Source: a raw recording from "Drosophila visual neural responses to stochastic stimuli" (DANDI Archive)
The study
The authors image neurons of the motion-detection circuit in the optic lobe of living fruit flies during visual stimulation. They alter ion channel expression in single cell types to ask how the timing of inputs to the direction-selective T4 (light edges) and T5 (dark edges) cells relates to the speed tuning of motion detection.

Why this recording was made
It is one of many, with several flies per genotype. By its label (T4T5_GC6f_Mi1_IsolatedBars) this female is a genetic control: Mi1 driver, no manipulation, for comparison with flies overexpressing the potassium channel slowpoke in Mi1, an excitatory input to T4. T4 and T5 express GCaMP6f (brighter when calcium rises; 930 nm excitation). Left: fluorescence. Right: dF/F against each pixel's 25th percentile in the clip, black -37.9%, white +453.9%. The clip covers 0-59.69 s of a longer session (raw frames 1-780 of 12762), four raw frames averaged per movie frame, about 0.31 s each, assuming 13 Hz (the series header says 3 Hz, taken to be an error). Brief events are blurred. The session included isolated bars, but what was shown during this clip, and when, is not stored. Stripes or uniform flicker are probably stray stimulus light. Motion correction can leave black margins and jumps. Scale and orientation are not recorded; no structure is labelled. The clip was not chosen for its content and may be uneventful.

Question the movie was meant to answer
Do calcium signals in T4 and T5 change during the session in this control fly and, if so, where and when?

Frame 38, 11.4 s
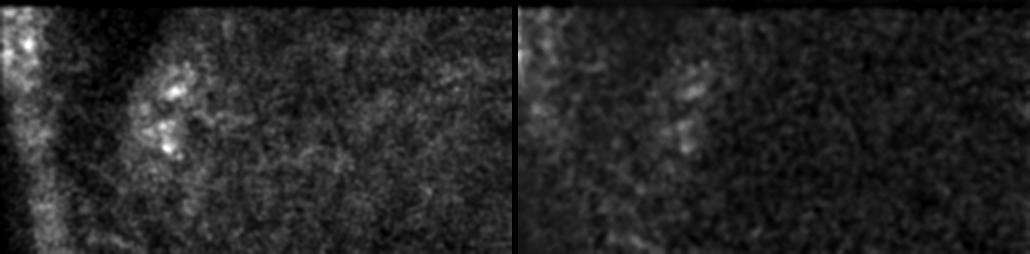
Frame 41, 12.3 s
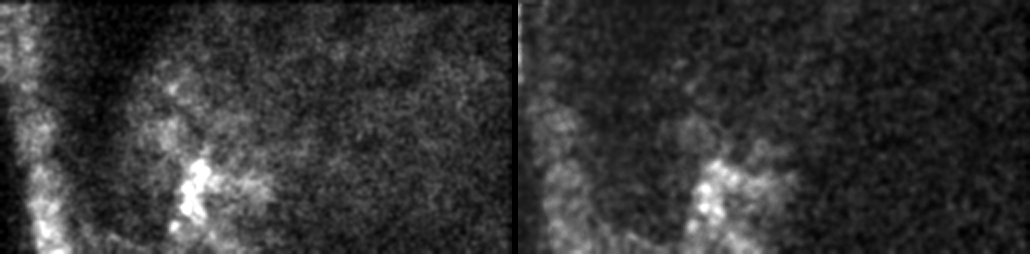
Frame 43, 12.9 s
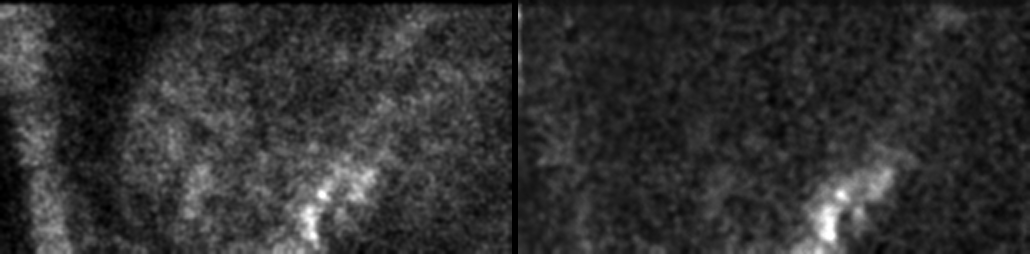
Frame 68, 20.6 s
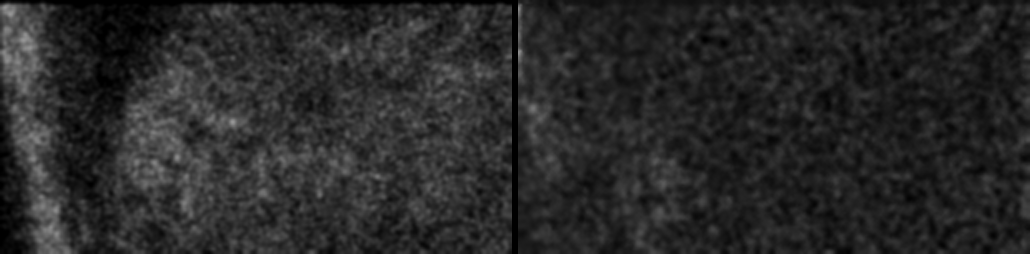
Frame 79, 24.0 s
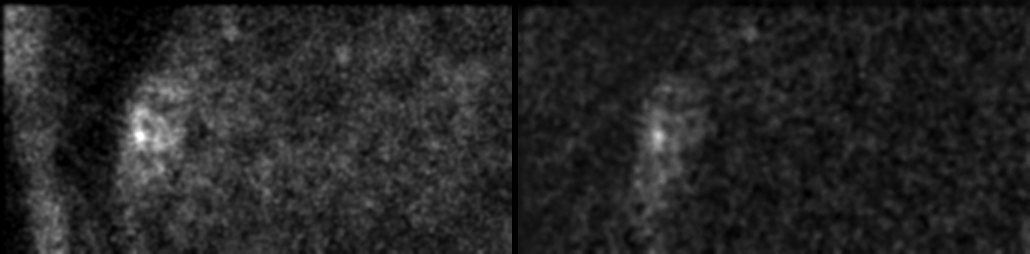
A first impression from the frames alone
The strip fires in order with two sweeps and is silent in the other two. Seen: in the first sweep activity moves from the strip's far end to its near end while margin activity moves the same way; in the third the strip order reverses. It does not clearly rise in the second or fourth. Established: T4 dendrites lie in the medulla and respond to light edges. Inference: the strip is probably T4 dendrites, giving a built-in T4 readout in an otherwise mixed T4/T5 recording, which matters because Mi1 feeds T4.

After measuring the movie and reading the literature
A strip of fly neurons answers only brightening
In one fly's visual brain, a narrow strip, probably the input branches of the T4 motion cells, lit up in order for two of two bright edges and for neither of two dark edges, which is what T4 cells are already known to do.

T4 and T5 cells report moving light and dark edges. Their axons mix in the lobula plate, but their dendrites lie apart: T4 in the innermost medulla, T5 in the lobula. The first reader suggested that a narrow strip beside the main neuropil is the T4 dendrite layer, because it fired in order in two of four sweeps.

The deciding tests could not be run: there is no stain, T4-only driver or stimulus log, and only the first minute of the session is available.

The observation holds. The strip responds in 2 of 2 sweeps now identified as light edges (peak dF/F 1.9-2.2 and 0.5-1.0, noise 0.03-0.04) and in 0 of 2 dark-edge sweeps (-0.08 and -0.03 over the pre-sweep level), though the margin is active in all four. A dark response below about 0.06-0.09, or hidden in the decaying plateau, is not excluded. The strip's order runs top to bottom in sweep 1 and reverses in sweep 3 (Spearman 0.97 and -0.88), for every binning tried. The traverse is only about two frames, each an average of four raw frames. Averaging could hide brief events but not create a reversal.

Margin activity runs left to right in sweeps 1 and 2 and right to left in 3 and 4. Each direction thus occurs once with and once without a strip response, so polarity, not direction, separates them, on one event per combination. Stray light in the dark gap steps up in sweeps 1 and 3 and down in 2 and 4, so the strip answers brightening, as T4 does. Strip and stray light start to fall before the margin sweep 2. A smaller strip rise near frame 30, missed by the reader, also comes as stray light rises.

Of five other movies, three show the light-only pattern in at least one strip or fibre region and two are unusable. By region it is clear in 3 of 5: a fibre bundle in rec_15982704 also rises about 0.2 in dark sweeps, and a corner strip in rec_15982437 lacks the sweep responses. Regions were picked by eye; order was not testable.

That the strip is medulla layer 10 is inferred from shape, fibres and polarity, at about 80%. Other ON-responding T4 parts remain possible. Nothing here tests Mi1.

The biology is known: nearest opened is PMC7069908, and T4 dendrites have been imaged before. The source paper could not be opened. What is left is practical: such clips may hold a T4-rich region and a stray-light record of screen brightness. Sustained strip calcium under a bright screen remains after subtraction, but is inconsistent in size.

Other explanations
1. T5 dendrites answering dark edges, polarity labels swapped. Against: the screen brightens in sweeps 1 and 3. About 5%.
2. Direction or position rather than polarity. Against: sweeps 1-2 and 3-4 share direction and activate the margin in all four. For: one event per combination. About 4%.
3. Other ON-responding T4 parts (axons, somata) rather than M10 dendrites. Pixels alone do not exclude it; the connecting fibres behave alike. About 10%.
4. Stray screen light. Explains about 25-27 units everywhere and part of the plateau; cannot explain local, ordered peaks of up to 453 units after subtraction. Under 1% for the peaks.
5. Motion, focus or registration. Against: shifts are small and order reverses with stimulus direction. Under 1%.

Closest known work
Nearest: PMC7069908 (opened), a review reporting Maisak et al. 2013: T4 answers moving ON edges with little or no OFF response, T5 the reverse. Same: polarity split. Different: cell-specific drivers, where here place separates the cells in a mixed line.
PMC5582866 (opened): places T4 and T5 dendrites in medulla and lobula; uses ON and OFF edges to separate them in the lobula plate.
PMC13096777 (opened): calcium imaging in T4c dendrites in the medulla with a driver that also labels T5. Same: dendrite site as T4 readout. Different: gratings, one subtype, solitary cells.
PMC6797552 (not opened, seen): second optic chiasm anatomy. PMC5047565 (not opened): T4/T5 terminal map.
Left as new: only that these particular clips contain such a region and a stray-light record of screen brightness; no new biology.

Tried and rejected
Orderly fall of the strip in sweeps 2 and 4: step times not monotonic along the strip. Order in silent sweeps and quiet windows: mostly undefined; one quiet window gave Spearman -0.08. OFF-only T5 counterpart at the top of the main view: not clean, spots rise in all four sweeps. Candidate lobula patch in rec_15982704: largest in sweep 2 (2.0) but late, and also up in sweep 1 (0.61). Far-left ROI in rec_15983094: lost to margins. Stray-light meter in others: dim pixels are brighter between sweeps 1-2 and 3-4 in rec_15983094 and rec_15982437, but not in rec_15982704 (246.6 bright epoch, 278.8 dark epoch), where motion spoils it.

